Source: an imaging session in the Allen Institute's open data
# A still picture that jumps: visual cortex tracks where the stripes fall

A mouse faces a screen of motionless stripes for several seconds at a time. Its primary visual cortex might be expected to respond briefly and then lose interest. The average of the 1,738 neurons recorded here does just that, but the individual cells do not. Hundreds of them keep reporting where the light and dark bars lie for as long as the picture lasts.

The surprise is that this report is steady for one orientation and restless for the other. With horizontal stripes, each picture calls up largely the same cells each time. With vertical stripes, the active group changes abruptly about eight times a minute while the screen stays the same. The possible groups form a closed ring, as they would if the stripes were being slid sideways across the retina. The likeliest cause is the mouse's own eye movements. No eye record was available, so that cause is an inference; the ring and its jumps are measurements.

## The circuit and the experiment

Each neuron in primary visual cortex looks at a small patch of the world. Many have separate zones that prefer light and dark, so they respond only when a bar of the right orientation falls in the right place. Input from the thalamus arrives mainly in layer 4 and the bottom of layer 3 and is passed upward. Layer 1, at the surface, contains only a scattering of inhibitory cells.

This 14-week-old male mouse made a calcium sensor, jGCaMP8s, in excitatory and inhibitory neurons alike, concentrated in their cell bodies. Eight planes, 400 µm wide and 40 to 320 µm deep, were each imaged about 9.5 times a second. They run from layer 1 to roughly the top of layer 4. Activity is given as ΔF/F, the percentage rise in a cell's fluorescence over its baseline.

The session was the 15-minute introductory stage of a change-detection task (Groblewski and colleagues, 2020). A static grating filled the screen and turned by 90° every 6 to 12 seconds, 120 times in all. Free water followed each change by 0.15 s. Each orientation came in two versions, here called A and B, related by a half turn that should swap the black and white bars. I follow the usual display convention in calling the 0° and 180° gratings vertical.

The mouse showed no clear sign of having learned anything. It licked within a second of only 11 changes, against about 9 expected by chance. It ran 77% of the time, typically at 13 cm/s, and rested mostly in the first five minutes. This is a cortex at the start of training, in an active animal.

## What the cells did

### 1. The average forgets the picture within a second, while single cells keep it

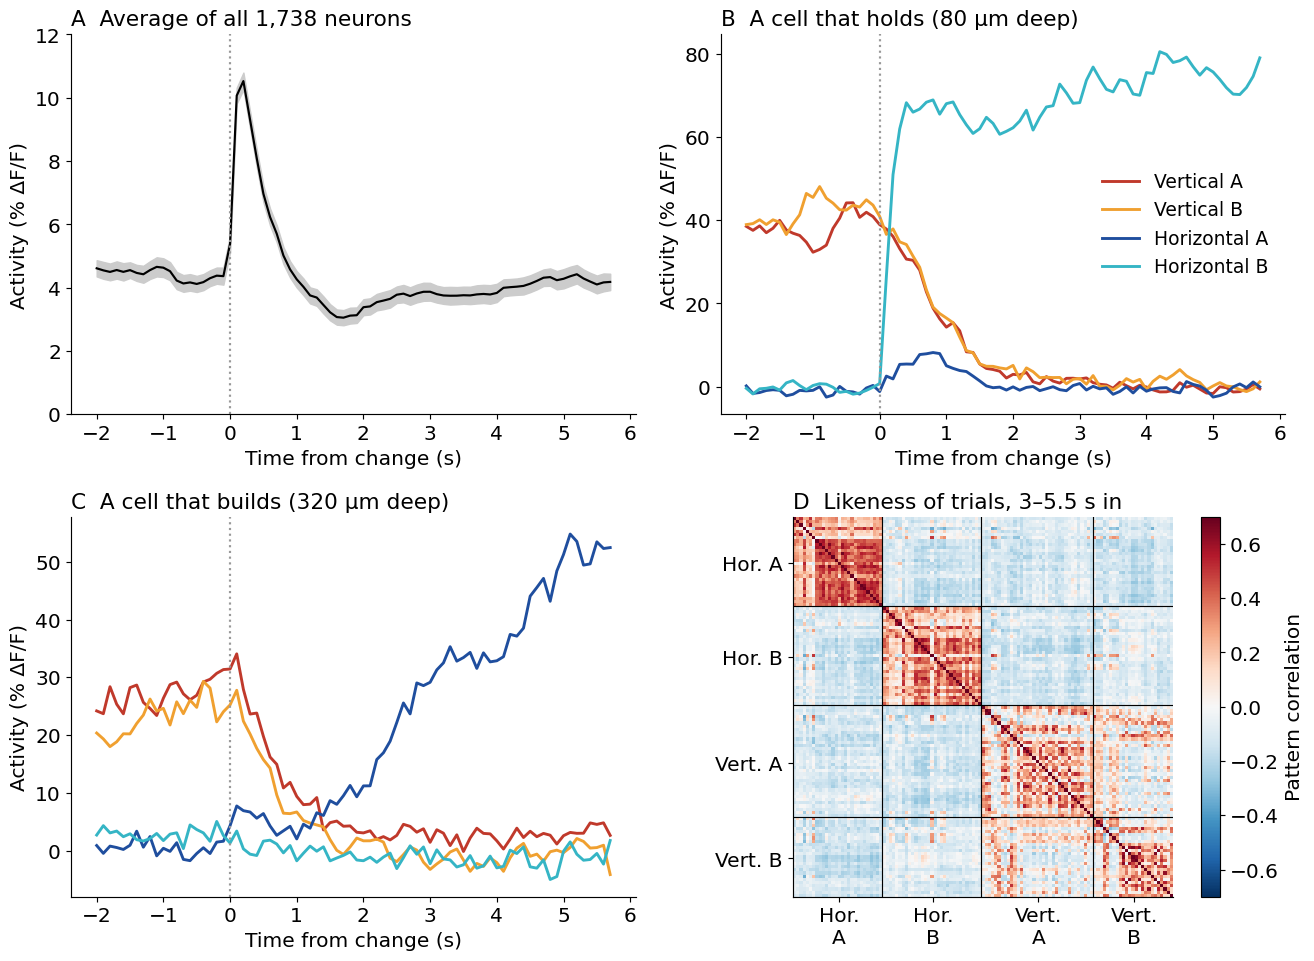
A change of grating excited 68% of neurons, or 44% after full subtraction of the neuropil, the background glow around each cell. Mean activity rose from 4.3% under the previous grating to a peak of 10.5% at 0.2 s and was back at its starting level by about 1 s (panel A). The burst began before the water arrived, and the very first grating evoked one without any water, so it is mainly visual. One transition was an unexplained exception. Going from vertical B to horizontal B raised the mean on only 7 of 13 occasions, against 100 of 106 for the others.

The flat average that follows hides an exchange, in which one group of cells switches off as another switches on. Between 3 and 5.5 s after a change, 82% of neurons still differed reliably among the four gratings, although most differences were modest.

These cells cared about more than orientation. The two horizontal gratings were distinguished by 53% of neurons. Their population patterns lay as far apart as those for horizontal and vertical stripes: 0.70 against 0.58 to 0.66, in units of a cell's ordinary fluctuation. The most selective neuron sat at 74% ΔF/F for horizontal B and at 1% or less for the other three gratings (panel B). Its weakest trial with that grating beat its strongest trial with any other. It is active before vertical gratings in the figure only because its preferred picture often preceded them.

Preferences were intermingled but not random. The share of selective cells favouring horizontal A rose from 33% on one side of the field to 73% on the other, about twice as steeply in upper planes as in lower ones. The probable mechanism is ordinary receptive-field geometry. A cell stays active while a bar covers its light or dark zone, and the cortical map of visual space gives neighbours a similar view of the bars.

### 2. Vertical stripes place the population on a ring

The vertical gratings behaved differently. Only 22% of neurons distinguished A from B, or 38% on running trials alone, and repeats of the same picture often evoked unlike patterns (panel D above). That looks like unreliability, but it has a simple structure.

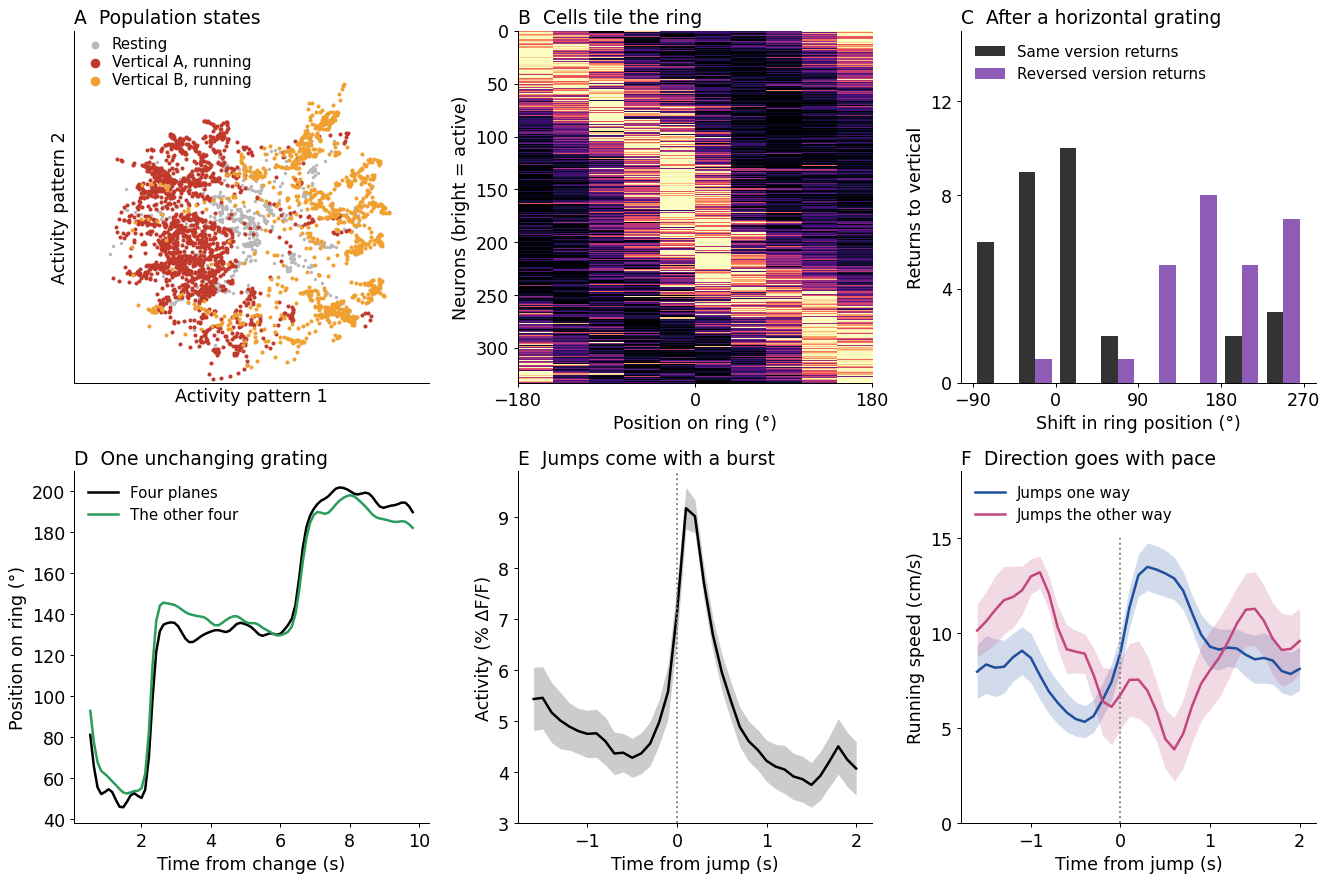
During vertical stripes, the two strongest patterns of activity, apart from the overall level, traced a ring whose centre was nearly empty while the mouse ran (panel A). Different cells were active at different places around it, and together they covered the whole circle (panel B). Two separate sets of neurons, in alternating planes, agreed on the position around the ring to within a median of 6°.

Ring position described the cells much better than the picture did. Read from other planes, it predicted more than a tenth of the variation in activity, on held-out trials, in 41% of neurons. The identity of the grating did so in 6%, and running together with slow drift in under 5%. Once ring position was known, knowing which vertical grating was on the screen added almost nothing.

A ring is what a repeating pattern should produce. Slide stripes sideways and they recruit one set of cells after another, until a shift of one full cycle brings back the first set. Degrees on the ring would then be fractions of a stripe cycle, not degrees of visual angle.

This reading predicts that swapping black and white should move the population half a turn. It did (panel C). When vertical stripes returned in the opposite version, after about 7 s of horizontal stripes, the population reappeared on average 178° from where it had left off. When the same version returned, the average shift was −28°, near zero though measurably short of a perfect return.

Some of this follows from each version having a favoured side of the ring. But successive presentations matched better than randomly paired ones, 0.49 against 0.17 on a scale where 1 is identical, or against about 0.3 for pairs matched for running and time in the session. Something outlasted the intervening picture, and the position of the eye is the obvious candidate.

### 3. The population moves around the ring in jumps that resemble saccades

Ring position mostly held still, drifting about 5° in a second, and then leapt (panel D). There were 45 jumps larger than 45° in 334 s of steady vertical stripes. The median jump was 76°, about a fifth of a cycle, and took roughly half a second, a figure lengthened by the sensor and by smoothing. When one set of planes jumped, the other moved the same way in 46 of 47 cases.

Each jump was typically accompanied by a burst across the population, about three-quarters as high as the burst at a real change of grating (panel E). The mouse's pace dipped by an average of 3.7 cm/s just beforehand, and what followed depended on the jump's direction (panel F). Two-thirds of jumps went one way round the ring, and nine in ten of those came as the mouse sped up, by 5 cm/s on average. With jumps the other way, it slowed by an average of 3 cm/s. Licks were no more common near jumps than at other times.

Other work supplies a mechanism. Head-fixed mice make rapid, mainly horizontal eye movements, or saccades, which accompany attempts to turn the head (Meyer and colleagues, 2020). Saccades across a vertical grating drive visual cortex both through the shift of the image and through a non-visual input from the pulvinar nucleus of the thalamus (Miura and Scanziani, 2022). A sideways glance moves vertical bars onto new receptive fields, whereas it slides horizontal bars along their own length and changes little. My guess is that the eye shifts one way as the mouse speeds up and back as it slows.

A jolt of the brain under the microscope is the main rival, and it should not care about stripe orientation. Slowdowns were equally common under both orientations, 88 each. Yet large steps in the dominant activity patterns occurred 40 times with vertical stripes and only 9 times with horizontal ones, over similar durations. The ring also survived full subtraction of the neuropil. A ring generated inside the brain cannot be excluded, but it would have to single out one orientation and reverse with the bars.

The bursts were much less particular. While the screen stayed unchanged, 76 sizeable ones occurred under vertical stripes and 56 under horizontal stripes, so they may owe as much to movement or arousal as to a shifting image.

### 4. One hidden variable creates cell groups and can make one picture look like another

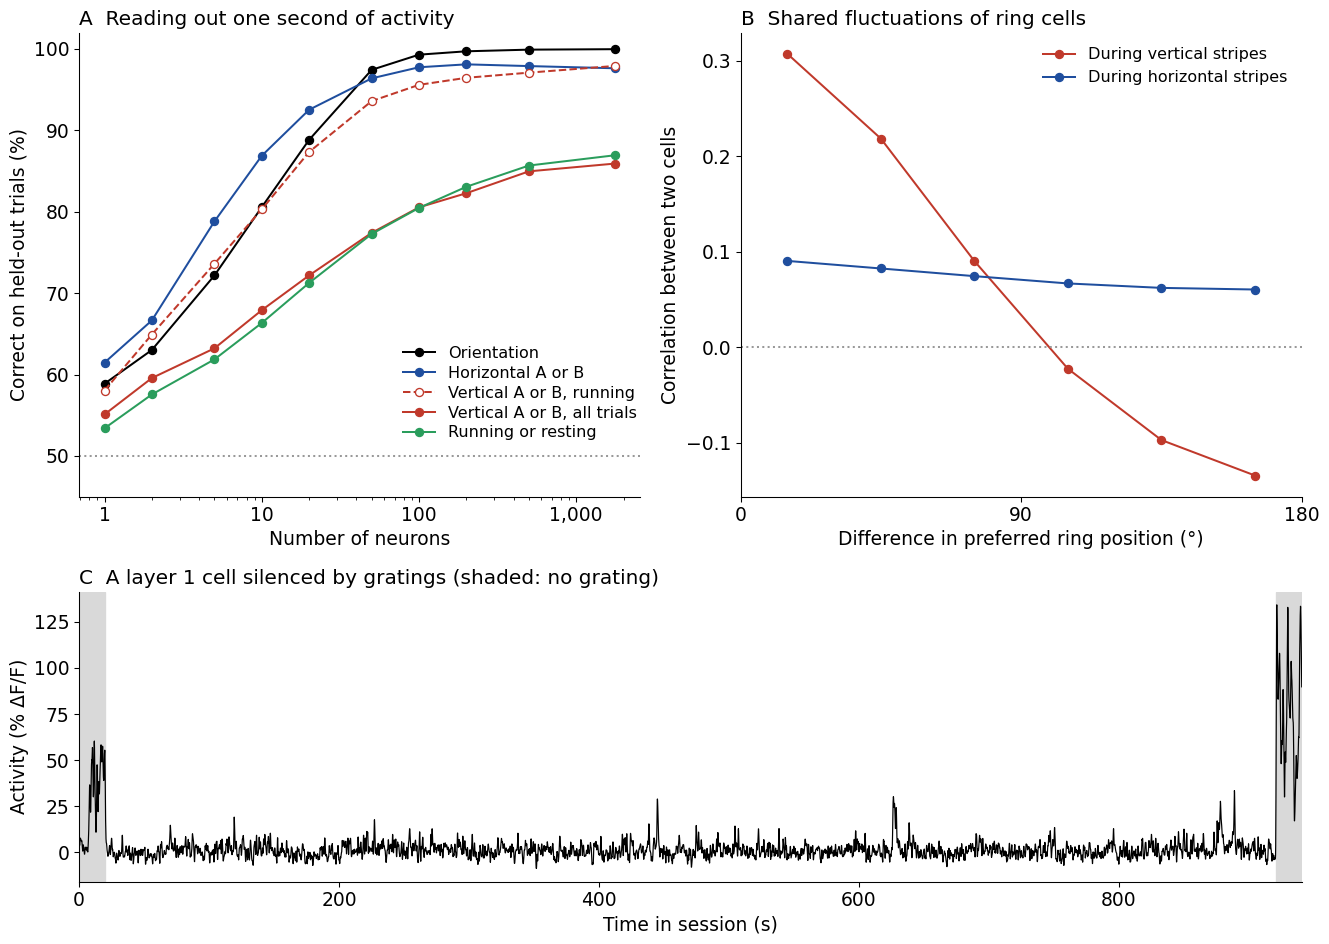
A few cells were enough to identify most features of the picture (panel A). From one second of activity, 4 s after the change, 20 randomly chosen neurons gave the orientation correctly on about 90% of held-out trials and 50 gave 97%. Ten neurons told the horizontal gratings apart about 88% of the time, and the whole population reached 98%. Running could be told from rest with about 80% accuracy using 100 cells.

The vertical gratings were harder. Accuracy was about 83% with 200 neurons and only 86% with all of them. The cells were not imprecise: 50 of them gave the ring position reported by other planes to within 13°, against 58° for a fixed guess. They simply all shared the same displacement, and it went with behaviour. The population sat on the side of the ring usual for the other version in 8 of 10 resting trials, all eight early in the session, but in only 2 of 43 running trials. On running trials alone, accuracy reached 98%. If a resting eye position makes A look like B on the retina, adding neurons will do little to undo the confusion.

The same variable organised which cells fluctuated together (panel B). During vertical stripes, pairs of ring-following cells in different planes had a correlation of 0.30 if their preferences were similar and −0.13 if they were opposite. Such pairs could be mistaken for rival assemblies wired to suppress one another. During horizontal stripes, however, the same pairs gave about 0.10 and 0.06. Accounting for ring position reduced the vertical values to about 0.1 and 0.05.

These groups therefore probably reflect common visual input more than mutual wiring. What remained was a weak shared fluctuation, averaging 0.07 across all pairs.

### 5. The picture persists during running and fades at rest

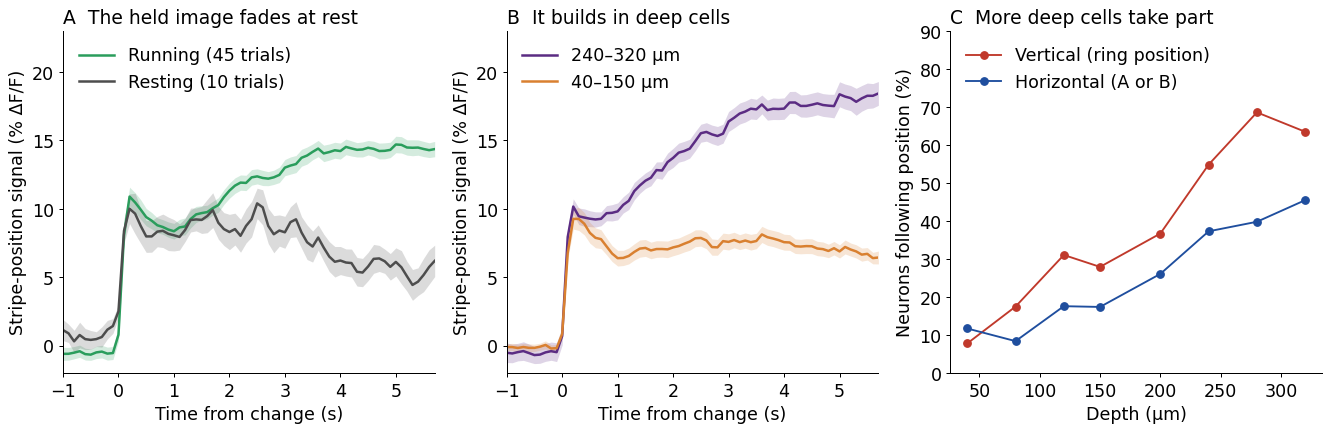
Horizontal stripes offer a stable measure of how well the picture is held: the activity of cells that prefer the version on the screen, minus that of cells preferring the other. In the first half second this signal was much the same whether the mouse went on to run or to rest, 9.8% against 9.0%. By 5 s it had grown to 14.4% on 45 running trials and fallen to 5.6% on 10 resting trials (panel A; p < 0.0001).

Rest was concentrated early in the session, but the difference held within the first half alone. Nor did the resting cortex merely switch to another equally strong pattern. The overall distance between the patterns for A and B was halved. Vertical stripes agreed, with the ring shrinking at rest to 55% of its running radius.

Locomotion is known to shift visual cortical neurons from transient towards sustained responses on a subsecond scale (Horrocks and colleagues, 2024). Here a similar effect extends over several seconds. Arousal may keep thalamic input flowing. Alternatively, running may jiggle the eye enough to refresh an image that would otherwise fade. With ten resting trials and no view of the pupil, this session cannot separate the two.

### 6. Deep cells hold the picture better than upper cells

Upper and deep cells began with similar position signals and then parted (panel B). Between about 1 s and 5 s, the signal at 240–320 µm grew from 11.0% to 17.9%, rising on 50 of 59 trials. At 40–150 µm it stayed near 7%. Some deep neurons barely responded for a second and were still climbing at five, like the one in panel C of the first figure.

More deep cells took part, too (panel C here). Ring position explained over a tenth of the variation in 62% of deep neurons and 26% of upper ones. For the horizontal pair the figures were 40% and 15%. The gap remained among cells of matched signal quality. Ten deep cells and ten upper cells identified the horizontal version equally well at onset, both 80%. Later the deep cells reached about 92% while the upper cells stayed at 80%.

Sustained, position-specific activity fits cells close to the thalamic input. Much of the slow climb may be calcium accumulating in the cell. In estimated firing, the deep signal halved within the first second and then rose by only about 20% while fluorescence grew by about 60%. At 5 s it stood at just over half its onset strength, against a quarter in upper cells. The safe conclusion is that deep cells adapt less. A gradual weakening of inhibition is one guess at the remaining growth.

Running also seemed to act differently with depth. Faster running went with lower activity in 40% of upper cells but in only 2% of cells at 280–320 µm, where 24% increased. I trust this less. The neuropil showed a stronger version of the same gradient, so widening surface blood vessels could have dimmed the upper planes.

### 7. A few cells are suppressed by every grating

Seventeen neurons, about 1%, were markedly more active in the 20 s without a grating at both ends of the session than under any of the four gratings. Comparable stretches taken from the middle of the session yielded at most one such cell. The seventeen occurred at all depths, and most still had bouts of activity during the stripes.

The most striking lay in layer 1, 40 µm down (panel C of the readout figure). It averaged 31% ΔF/F before the gratings began, 1% through fifteen minutes of stripes, and 72% once they ended. Its surrounding neuropil hardly changed. The mouse was running in both blank periods, as it was for most of the session, and the cell's return at the end argues against bleaching or drift.

Its depth makes it very likely an inhibitory neuron. Suppression by high-contrast gratings is known in inhibitory cells that express the peptide VIP (Millman and colleagues, 2020), though this cell's type is unknown. Continuous inhibition from pattern-driven neighbours would explain its silence. If so, even the flat stretches of the population average conceal steady inhibition that lasts for minutes.

## What this adds up to

In this one mouse, before any evident learning, the upper cortex carried two messages. A brief, widespread burst marked changes of image. A lasting, selective pattern said where the bars now lay, most strongly in deep cells and during running.

Neither depended on the screen alone. The lasting pattern appears to follow the image on the retina, and bursts of more than half strength also occurred when the screen had done nothing. That would pose a problem for the task ahead. Orientation would be the safer cue, though it too must be learned across bar positions: a 50-cell readout trained on some positions scored only 64% on the opposite ones. Whether training leads the animal to use it, or to hold its eyes still, is a question for later sessions.

